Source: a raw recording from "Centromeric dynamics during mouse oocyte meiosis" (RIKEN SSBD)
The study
A collection of confocal time-lapses of mouse oocytes in meiosis, on SUMO, PIAS ligases, Sgo2 and PP2A at centromeres and on centromeric cohesion. Rec8 is a meiotic cohesin subunit; CENP-C is a kinetochore protein.

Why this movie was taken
It is one of several recordings of oocytes expressing dominant-negative PIAS tethered to kinetochores through a Rec8 fragment. Here the fragment is, by its name, cleavable; companion movies use a version named non-cleavable (nc), for comparison. Left panel: green is mNeonGreen on the PIAS(dn)-Rec8f-CENP-C fusion, magenta is H2B-mCherry (chromosomes), shown as a maximum projection of 10 planes 2.6 µm apart. Right panel: transmitted light, middle plane only. Field 30 µm, 0.119 µm per pixel; 161 frames about 5.86 min apart, 0 to 937.1 min. The stage at the first frame and any treatment times are not recorded. One frame is missing and black. Jumps of the whole field are probably the microscope re-centring. Images are smoothed, gamma 0.8, with one fixed contrast per channel, so a weak channel can show mostly background; bleaching is uncorrected. The movie was not chosen for what it shows and may be uneventful.

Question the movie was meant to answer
When and where is the tethered fusion detectable, and how do the chromosomes behave over time in an oocyte expressing it?

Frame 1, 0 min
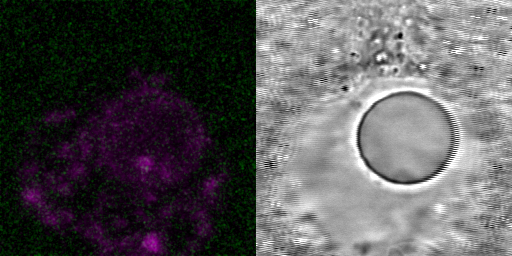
This is a fully grown mouse oocyte still held in prophase I. Its large, clear nucleus (the germinal vesicle) is intact and holds a round nucleolus about 11 µm wide, set in granular cytoplasm. H2B-mCherry is weak and spread through the nucleus, with brighter clumps near the nucleolus and toward the nuclear edge. These are probably heterochromatin where centromeres cluster. I see no complete bright chromatin shell around the nucleolus, but the label is too faint to classify the chromatin state.

In other work, a rise in Cdk1 activity dissolves this nucleus and condenses the homologous pairs into bivalents, which a spindle then aligns. Separase cuts Rec8 along the arms at anaphase I, while Sgo2 and PP2A protect centromeric Rec8 until meiosis II.

The fusion uses CENP-C to carry dominant-negative PIAS to kinetochores, so it should interfere with SUMO ligation there. The Rec8 fragment presumably makes the tether cuttable by separase, releasing PIAS(dn) at anaphase unless the fragment is protected. The mNeonGreen channel now shows only scattered noise, even over the chromatin clumps, so no centromeric fusion is detectable. It may be not yet made, too scarce, or not yet loaded. The movie can show when it appears and whether the chromosomes then align and separate.

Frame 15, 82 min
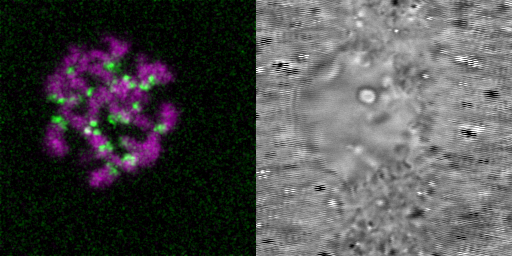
The oocyte has resumed meiosis and broken down its germinal vesicle, mostly between 53 and 64 min. By 53 min the chromatin had drawn into threads along the nuclear edge and around a still-large nucleolus. By 59 min the large nucleolus was no longer outlined, and by 70 min the nuclear outline was lost, with perhaps a small round remnant of the nucleolus left, as expected when Cdk1 activity dissolves lamina and nucleolus.

The chromosomes have gathered from about 25 µm across to a ball of 15-18 µm, most of it between 59 and 70 min. By 82 min they are stubbier and brighter, probably condensing bivalents, not yet aligned. A clear zone still surrounds them.

The PIAS(dn) fusion is first detectable at 64 min as faint foci on the gathering chromosomes, and the foci are several-fold stronger by 82 min. Many lie at the ends or edges of chromosome masses, some in close pairs, which fits telocentric mouse centromeres. Its appearance within minutes of breakdown suggests that the fusion gained access from the cytoplasm, or that CENP-C binding rose; rising synthesis could also contribute.

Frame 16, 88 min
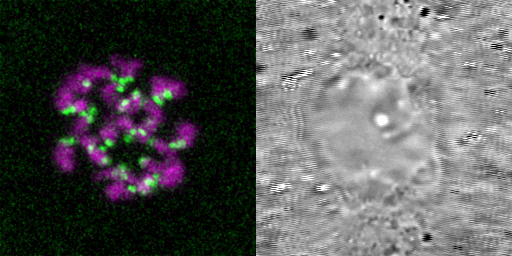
The chromosomes are still individualising in early prometaphase, and more of the PIAS(dn) fusion is collecting on their centromeres. Over these 6 min the chromatin masses have become more distinct, with darker gaps and a few stubby rods and a curved, loop-like body now recognisable, as expected while condensin compacts bivalents. The group is still about 17 µm across, so the gathering that followed breakdown has paused. No plate or belt has formed.

The fusion foci are brighter and sharper, in pairs and short rows at chromosome ends, many facing the interior of the group. A tight cluster between neighbouring masses may be centromeres still grouped after sharing a chromocentre, though overlap in the projection could also produce it. The rise fits continued loading through CENP-C, with some contribution possible from focus. Signal off the chromosomes stays near background, so the visible fusion is centromeric.

The organelle-poor zone persists, so cytoplasmic granules have not yet filled the former nuclear space. The small round body inside it also remains.

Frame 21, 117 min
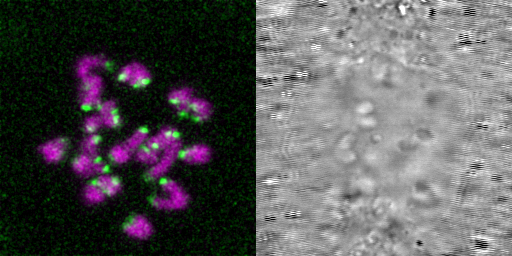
The bivalents are separating from one another and moving outward, a transition into prometaphase proper. The group stays compact until about 94 min, gaps open by 100 min, and by 117 min the chromosomes spread over roughly 20-22 µm, up from about 17. Little further expansion follows 111 min. In other mouse oocytes, a growing ball of microtubules carries individualised chromosomes to its surface; that probably drives this spread, though tubulin is unlabelled. No belt or plate has formed.

Continued compaction has made single rods and a curved body distinguishable, although some central chromosomes still overlap. The curved body carries a PIAS(dn) fusion focus at each end, fitting a bivalent whose two homologous centromeres are held apart while its arms remain linked. Several outer bivalents keep their foci on the inward side, as early contact with central microtubules would predict. Fusion brightness shows no clear further rise.

The condensed bivalents are now visible in transmitted light. The clear zone persists with a fainter rim, and the small round remnant can no longer be told from chromosomes.

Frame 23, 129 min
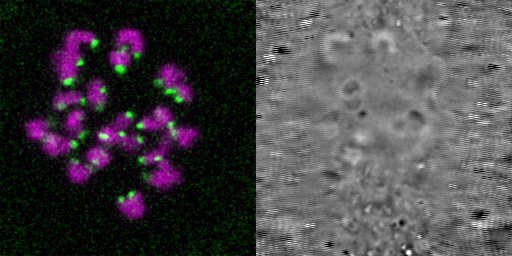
The bivalents stay dispersed in prometaphase, turning and sorting individually rather than spreading further or congressing. The group still spans about 20-22 µm, so outward movement has levelled off, and no belt or plate has formed. Its overall shift is shared by most chromosomes and is probably movement of the whole oocyte or recentring.

Within the group, the upper bivalent changes from a rounded mass to an arch with PIAS(dn) fusion foci toward its lower ends, probably by turning in the projection. Two crowded central chromosomes also become easier to separate.

Many peripheral bivalents now surround a chromosome-poor interior with their centromere foci facing inward: the upper ones point down, the lowest one up. This strengthens the earlier idea of a central microtubule mass engaging kinetochores or pushing arms outward, though tubulin is unlabelled. Stable bipolar attachment, which would draw homologous centromeres apart along a common axis, is not evident.

The fusion stays confined to centromeres, without a clear rise.

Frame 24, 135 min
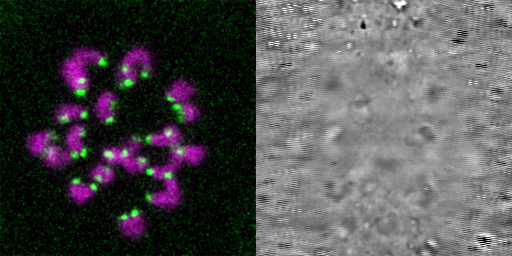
The bivalents are still in prometaphase, reorienting within a group that remains about 21-22 µm across, so neither congression nor stable biorientation has begun. The roughly 2 µm shift is shared by the whole group and is not chromosome transport.

Individual turning is clearest at the top. One bivalent opens into a cleaner arch, with PIAS(dn) fusion foci at both lower ends. In its neighbour, a focus that lay beside the inner edge now overlies chromatin close to the lower end. Each arch also shows a third focus, so the simple reading of one bivalent with two centromeres may be incomplete; a second, overlapping bivalent or separated sister centromeres could explain it.

Many outer centromeres still face the chromosome-poor interior, including the lowest pair. This persistence fits continued contact with central microtubules, though these are unlabelled.

Some fusion foci brighten while a central one fades, probably as centromeres move between optical planes, so I infer no net loading or release.

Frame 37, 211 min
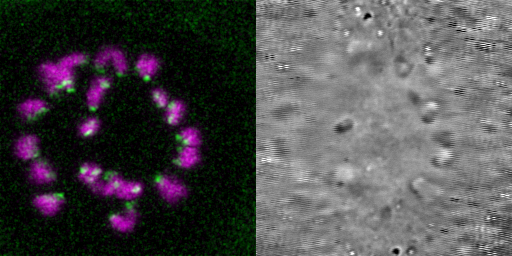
The bivalents have reorganised from a scattered group into an open ring, probably the prometaphase belt, seen roughly along the future spindle axis. Until 158 min a chain of bivalents still crossed the middle; by 176 min it had begun moving outward, and by 199-211 min it formed part of the lower rim around an empty interior about 9-10 µm wide. The group's overall width stays near 22 µm, so the bivalents were redistributed rather than spread further. A spherical shell should leave some chromosomes over the centre in projection, which favours a belt. In other mouse oocytes, chromosomes form such a belt around the microtubule mass before it becomes fully bipolar.

Many centromeres still face inward. One inner bivalent lengthened, its fusion foci moving from about 2 to over 4 µm apart by 199 min, then shortened; spindle pulling or tilting could explain this.

The PIAS(dn) fusion remains centromeric, but many foci are dimmer and less compact. Bleaching, focal depth or partial loss are possible; separase release is unlikely, as no homologues have visibly separated.

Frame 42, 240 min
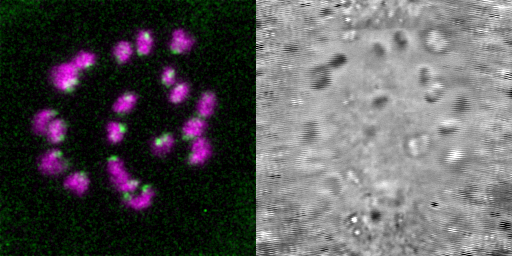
The bivalents are still rearranging in prometaphase, and the open ring has partly refilled without forming a metaphase plate. One bivalent leaves the lower rim by 223 min, and a second separates from the lower cluster at 228 min and moves inward by 234-240 min. Meanwhile, an inner upper bivalent joins the upper rim. The group remains about 21-22 µm wide, so this is exchange within it. In other mouse oocytes, chromosomes first congress to the rim of the future spindle equator as a belt, and those that move to its inner region stretch earlier than those left outside [PMC12457643]. The inward moves therefore fit a belt seen end-on, though a tilting belt or bivalents moving over a curved microtubule surface would also fit.

Attachment probably remains unstable. One inner bivalent shows PIAS(dn) fusion foci at opposite ends, about 2 µm apart, at 223-228 min, then loses that clear arrangement. A lower bivalent elongates, with end foci nearly 4 µm apart by 240 min, suggesting pulling or tilting.

About 19 bodies are distinguishable, close to the expected 20 bivalents, so homologues appear still joined. The fusion stays centromeric; its fluctuating foci show no clear release.

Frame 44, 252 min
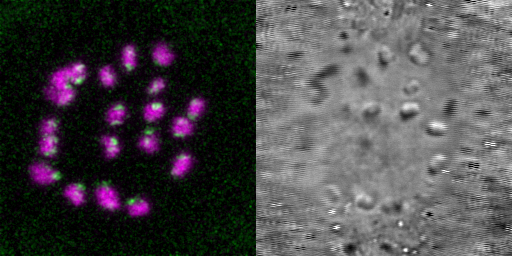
The bivalents are still exchanging places in prometaphase, and no metaphase plate is forming. The group remains about 21 µm across, and most of its drift is shared. Relative to that drift, one upper-right bivalent moves inward by roughly 2 µm, leaving four bivalents in the interior, while the elongated lower one rejoins the lower rim.

That lower bivalent also shortens to about 3 µm by 252 min. Its stretch at 240 min was therefore transient, reflecting either tension that relaxed or a tilted or overlapping body. An inner bivalent now shows PIAS(dn) fusion foci at opposite ends, nearly 2 µm apart, as brief biorientation would predict. Its neighbour instead has paired foci at one end, and the bivalent below carries a focus protruding beyond the chromatin, perhaps a centromere being pulled. With no common axis among them, attachments are probably still being corrected.

About 20 bodies are visible, supporting intact bivalents. The fusion remains centromeric, without clear loss.

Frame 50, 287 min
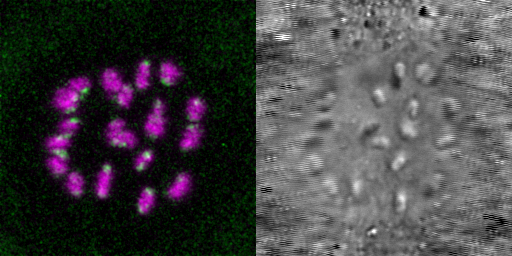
The bivalents remain in prometaphase, but they have begun drawing closer together and some may be starting to biorient. The group narrows gradually from about 21 to 18.5-19 µm, reversing the long plateau near 21-22 µm. A microtubule mass reorganising toward a bipolar spindle, or early congression, could do this, though a change in tilt would also narrow the projection. No metaphase plate has formed.

Neighbours still rearrange. Two inner bivalents meet by 258 min and stay together, while another emerges from beneath its neighbour by 269-275 min and moves toward the lower rim.

The lower-right bivalent keeps PIAS(dn) fusion foci near opposite ends from 258 to about 281 min, longer than the earlier transient examples. By 287 min the departing inner bivalent and the bottom one show end foci along a similar axis, as local biorientation would predict. Left-side bivalents lie across this axis, so alignment is not general.

About 20 bodies remain, consistent with joined homologues, and the fusion stays centromeric without clear release.

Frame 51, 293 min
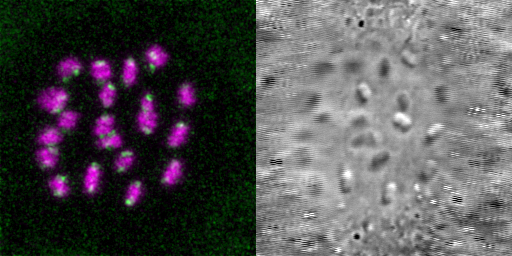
The bivalents are becoming more uniformly oriented, as expected if more homologous centromeres are being captured by opposite sides of an organising bipolar spindle. Rods in the lower and right parts of the group now lie along a similar axis, several with PIAS(dn) fusion foci at both ends. The small inner bivalent keeps its end foci about 2 µm apart despite the oocyte's drift, so its arrangement looks steadier than the brief examples before. An upper bivalent has also separated from its neighbour and turned onto roughly this axis.

Orientation is ahead of congression: the group is still about 19 µm across in both directions, with no plate. The overlapping upper-left pair has come apart, and most left-side bivalents remain rounded or without a clear axis. The long inner body has end foci nearly 4 µm apart, but transmitted light resolves two bodies there, so this is not reliable evidence of stretch.

About 20 bodies remain, and the fusion is still centromeric. Brighter individual foci probably reflect focal depth.

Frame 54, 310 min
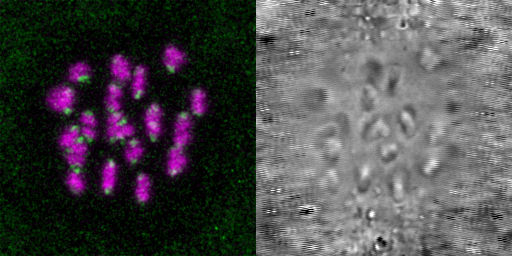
The bivalents are settling onto a shared axis, as expected while a bipolar spindle captures homologous centromeres from opposite sides. The small inner bivalent has kept its PIAS(dn) fusion foci about 2 µm apart at opposite ends since 293 min and has turned closer to this axis. The bottom two and several right-side rods also hold it, making stable biorientation likelier than in the earlier flickering pairs.

Congression has not followed. The group stays about 19 µm long along the axis, with bivalents in end-to-end chains rather than across a plate. Its lower half instead narrows across the axis, from about 18 to 15.5 µm, mainly as left-side bivalents move inward and crowd together by 310 min. A spindle narrowing as it elongates could do this, though tilt could contribute.

Exactly 20 bodies separate at 299 min, supporting joined homologues. The long inner body splits into two then, confirming overlap. The fusion remains centromeric, and foci that switch ends probably reflect focal depth.

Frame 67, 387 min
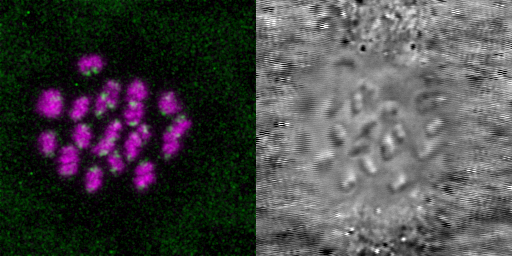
The bivalents are drawing together along their shared axis, probably the start of congression, although no plate can be recognised in this projection about 5 h after nuclear breakdown. The group shortens from about 19 to 16 µm along the axis while staying near 18 µm across it, and after 375 min an upper bivalent moves about 3 µm inward. This weakens my suggestion that an elongating spindle was shaping the group. Tilt could contribute: many rods lean together by 328 min, look shorter and evenly spaced at 346-357 min, as a layer seen more end-on would, then lean again by 369-375 min. A common spindle, or the whole oocyte, is probably rocking.

One upper-left bivalent moves against this trend. It leaves the rim after 340 min, stands almost 6 µm from its nearest neighbour at 369-375 min, instead of about 3.5 µm before, and is back to about 4 µm by 387 min. Its PIAS(dn) fusion foci lie along the group-facing edge rather than at opposite poles, as expected before biorientation, so attachment is not settled, though tilt may exaggerate the distance.

About 19-20 bodies remain, so homologues appear joined. Many centromeric foci look fainter; bleaching or depth could explain this, and nothing indicates separase-dependent release.

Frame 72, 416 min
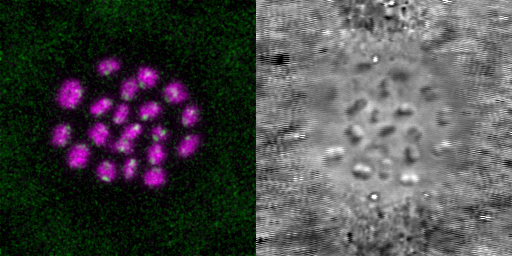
The bivalents have probably lined up on a plate that now faces us almost end-on, with the spindle axis close to the optical axis. By 398 min the overlapping end-to-end chains have separated and the leaning rods look shorter and rounder, as expected if a shared spindle axis tilts toward the viewer. The bivalents then stay as an evenly spaced disc, about 17.5 by 15.5 µm, with some in the middle, unlike the earlier empty ring. Most also appear together in the single transmitted-light plane, favouring a fairly flat layer. Since depth is hidden, a thick or domed belt remains possible. A tilted plate can look unaligned in this projection, so alignment may have begun before this.

The topmost bivalent, which had stood apart, now sits about 3.5 µm from its nearest neighbour, at the disc's rim. Its PIAS(dn) fusion foci lie partly over its chromatin rather than only on the group-facing edge, perhaps through turning or late capture.

Twenty bodies separate clearly, so homologues appear joined. The faint foci remain centromeric, with no sign of anaphase or release.

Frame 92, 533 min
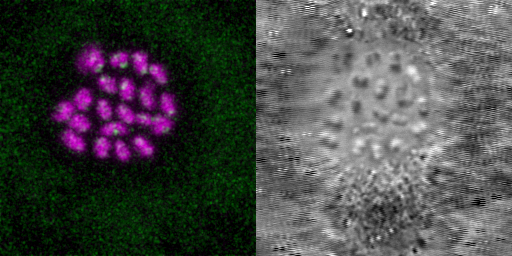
The bivalents are tightening into a more compact metaphase plate, still probably seen nearly end-on, about 8 h after nuclear breakdown. Most of the contraction comes between 457 and 492 min, and it ends at about 14.5 by 14 µm, down from 17.5 by 15.5 µm. Focusing of spindle fibres could draw the plate in. Tilt contributes to the intermediate shapes: at 457 min the bivalents look like overlapping rods and chains, then return to separate, rounded bodies, as if the plate rocked and came back.

The topmost bivalent leaves the rim a second time. It stands 5-5.5 µm from its nearest neighbour from 439 to 457 min, the last time with a bright PIAS(dn) fusion focus projecting toward the group, is back to 3.5 µm at 463 min, joins the rim by 474 min and stays. Repeated excursions fit an attachment that was not yet secure, followed by late capture through the leading centromere, though tilt may exaggerate the distance.

Twenty bodies remain, so there is no sign of anaphase I. Faint fusion foci persist on the chromosomes, without clear release.

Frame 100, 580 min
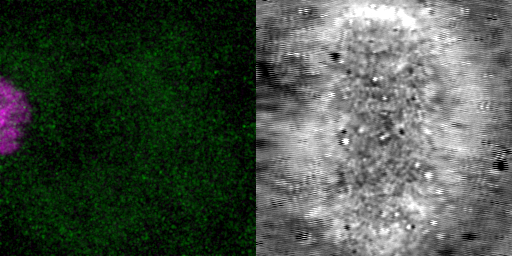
The oocyte has entered anaphase I, about 8 h after nuclear breakdown, as separase would allow by cutting arm Rec8. The bivalents are still one compact plate at 545 min, some of them longer than before. By 551 min there are roughly 30 or more smaller, overlapping bodies, and chromosomes have disappeared from the transmitted-light middle plane although the clear spindle zone persists. Separated homologues probably moved above and below that plane, which strongly supports the end-on plate. At 556 min, bright and dim bodies fit two sets at different depths.

The visible chromosomes then draw together, from about 17 µm across at 551 min to 12 at 562 and 9-10 by 574 min, forming a continuous mass, as chromosomes cluster at a pole. The other set may be hidden or outside the stack; no polar body is visible. The sideways displacement may include recentring.

PIAS(dn) fusion foci fade abruptly at 551-556 min, and at most a few are detectable to 580 min although H2B-mCherry stays bright. Separase release is plausible. However, centromeres lead toward the poles, here along the viewing axis, so they may lie beyond the imaged stack while the arms stay in it, and part of the mass is outside the field. The fusion did not prevent anaphase.

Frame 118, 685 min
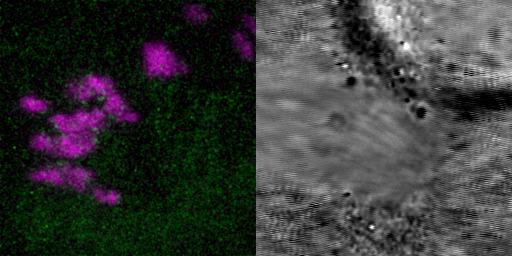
The oocyte has left anaphase I and is probably assembling a meiosis II spindle, without decondensing its chromosomes into a nucleus. The clustered mass resolves by 615 min into roughly 20 close-packed bodies about 11 µm across, as expected for one set of sister-chromatid dyads. PIAS(dn) fusion foci return from 597 min, and by 615-621 min they are as bright as just before anaphase. My suggestion that separase released the fusion at anaphase I is therefore weakened; protection of the fragment near centromeres by Sgo2-PP2A, or fresh loading, could explain them.

The set loosens by 633 min and scatters by 650 min, then its main part gathers into parallel, stretched rows within a fibrous, organelle-poor zone, probably the spindle. Two outlying bodies, about 16 µm from the group's centre at 662 min, return one after the other, the last touching the group by 685 min, as congression on a new spindle would do. No tidy plate forms by 685 min. Premature sister separation could contribute, but overlap prevents counting.

A cleft develops from about 650 min, with a compact chromatin body and dimmer ones beyond it, possibly in the first polar body. Fusion foci fade between 621 and 644 min and stay scarce although H2B-mCherry partly recovers by 685 min; cleavage, bleaching or depth could be responsible.

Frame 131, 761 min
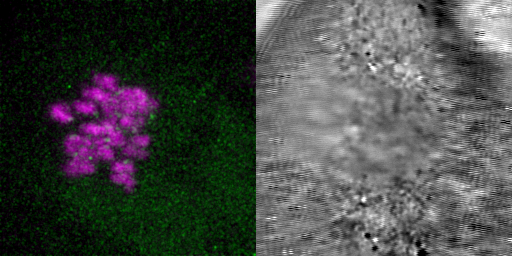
The oocyte is gathering its remaining chromosomes on the meiosis II spindle, about 3.5 h after anaphase I began, with no return to interphase. The stretched rows have already become a closer group by 697 min, reaching about 10 by 14 µm at 738-750 min, as a thick plate seen obliquely would look. By 761 min the group broadens to about 13 by 14 µm, with rounder bodies, while the spindle fibres lose their clear striation. The spindle has probably tilted toward the viewer. One chromosome stays at the outer edge, so alignment may be incomplete.

About 16-20 bodies can be distinguished at 761 min, favouring paired dyads over widespread sister separation, although overlap hides some.

PIAS(dn) fusion foci are visible again on many chromosomes, at about half their brightness before anaphase. Their earlier scarcity need not have been cleavage: protected centromeric fragment, newly loaded fusion or a change in depth could each bring them back.

The compact chromatin, probably in the first polar body, rounds up and moves from about 13 to 19 µm away by 750 min, then leaves the field.

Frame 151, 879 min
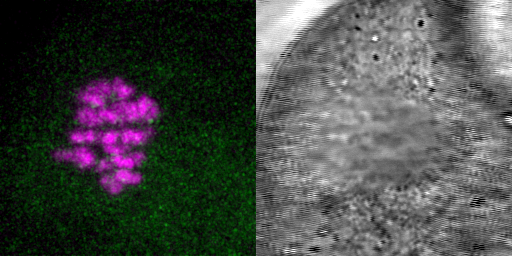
The oocyte is holding its chromosomes on the meiosis II spindle without starting anaphase II, about 5.5 h after anaphase I began. This fits metaphase II arrest, which in other mouse oocytes depends on Emi2 inhibiting the APC/C [PMC8013787], although a tidy plate is not established.

The group stays about 13-14 µm long with no separation into two sets. At 820 min it resembles a loose disc of roughly 20 rounded bodies, supporting sister chromatids still paired as dyads. Rods line up in rows parallel to spindle striations at 826-838 min, the disc-like look returns around 855 min, and rows form again by 867-879 min, when the main group is about 10-12 µm wide. The spindle therefore probably rocks between a more end-on and a more oblique view, and these rows need not mean disrupted alignment. Bodies protrude from different parts of the edge, on the upper side at 838 min and the lower side at 879 min, so incomplete congression remains possible but no single straggler is established.

PIAS(dn) fusion foci persist on chromosomes throughout. Their brightness varies from frame to frame with no sustained loss, as small changes in depth would cause.

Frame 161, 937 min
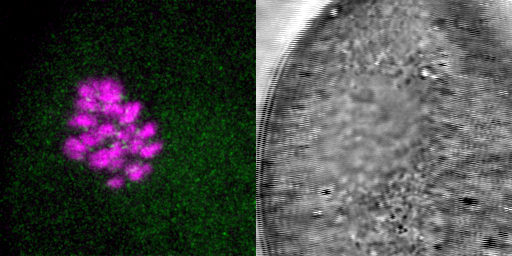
The oocyte still holds its chromosomes on the meiosis II spindle at the end of the recording, about 6.4 h after anaphase I began, consistent with metaphase II arrest. A gap opens between left and right chromosomes in the upper half at 908 min but closes by 920 min. It is not anaphase II, and the group ends about 12 by 13 µm.

The chromosomes keep rearranging. The parallel rows break into separate rods by 896 min, then many rods lean together by 920-925 min as the spindle striations tilt, suggesting that the spindle turned. The protruding body draws in, but small bodies remain at the lower edge and no tidy plate forms. Incomplete alignment is possible, and a single chromatid cannot be excluded, although roughly 18-20 bodies at 937 min still favour dyads.

PIAS(dn) fusion foci stay detectable from 884 min to the end at roughly steady brightness. Many lie between chromosomes in the interior, as centromere-linked sisters with outward arms would show. Protected fragment or continued loading from the cytoplasm could maintain them; neither is tested here.

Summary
The oocyte began in prophase I and broke down its germinal vesicle at about 53-64 min, as expected when Cdk1 rises. Homologous pairs condensed into bivalents, and the PIAS(dn) fusion appeared on their centromeres. The bivalents spread by 117 min, probably over an unlabelled microtubule mass, with many centromeres facing inward. They exchanged places for hours, then took up a shared axis from about 287-310 min, suggesting biorientation on an organising spindle. By 416 min they probably formed a plate seen end-on, which tightened by 533 min after one late bivalent joined.

Twenty bodies persisted and the plate was intact until 545 min. Anaphase I followed by 551 min, about 8 h after nuclear breakdown, as separase cutting of arm cohesin would permit. About 20 bodies, probably dyads, resolved by 615 min, scattered, and regrouped on a meiosis II spindle, stragglers included, with probable polar-body chromatin nearby. They remained there to 937 min, consistent with metaphase II arrest but without a tidy plate.

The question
The movie answers this partly. The fusion is undetectable to 58 min, first seen at 64 min and brightest on centromeres at about 100-160 min. It then dims steadily, halving roughly every 190 min, is lost from view at 556-592 min, returns by 615-621 min to its brightness just before anaphase, fades again by 644 min, and is weak but visible from about 760 min to the end. Chromosome behaviour is clear in outline: nuclear breakdown, long rearrangement, biorientation, anaphase I and probable arrest in meiosis II. The fusion therefore did not block anaphase I. The metaphase dimming is not a sign of cleavage: two other oocytes with the cleavable fusion and two with the non-cleavable one dim over a similar course (halving in about 190-270 min). Whether separase cuts the fusion remains unresolved, because a dip around anaphase also occurs with the non-cleavable form, and depth, overlap and bleaching intervene. A cleavable companion took about 6 h and a non-cleavable one about 6.6 h from fusion loading to anaphase I, so this oocyte is slow even among its own kind. With no oocyte lacking the fusion to compare, neither the slow alignment nor the untidy meiosis II group can be attributed to PIAS(dn).

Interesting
1. The fusion dims at centromeres while the diffuse cytoplasmic mNeonGreen signal roughly doubles between 135 and 430 min. That could suggest weaker centromeric retention with continued synthesis. However, one companion oocyte dims equally without any early rise in diffuse signal, so the two need not be linked, and bleaching is a simpler explanation. Steady H2B-mCherry does not exclude it. Confidence in exchange is low. Vary the laser exposure, and test exchange by FRAP.

2. Fusion foci vanish during anaphase I and return about 50 min later. With the spindle end-on, leading centromeres may simply have left the imaged stack; Sgo2-PP2A protection of the Rec8 fragment, or reloading of new fusion, could also explain foci after anaphase. I am fairly sure of the return, not its cause, and non-cleavable oocytes differ among themselves: one keeps clear foci in meiosis II, another almost none above a brighter cytoplasm. Image side-on spindles with a deeper stack, deplete Sgo2, and photoconvert a tagged fusion before anaphase.

3. One bivalent left the group twice, at about 357-381 and 439-457 min, the second time with a leading centromere focus, then joined by 474 min and stayed until anaphase. This may be unstable attachment followed by late capture, although tilt could exaggerate it. Confidence is moderate. Track centromeres in 3D with labelled microtubules and a Mad2 reporter, alongside controls.

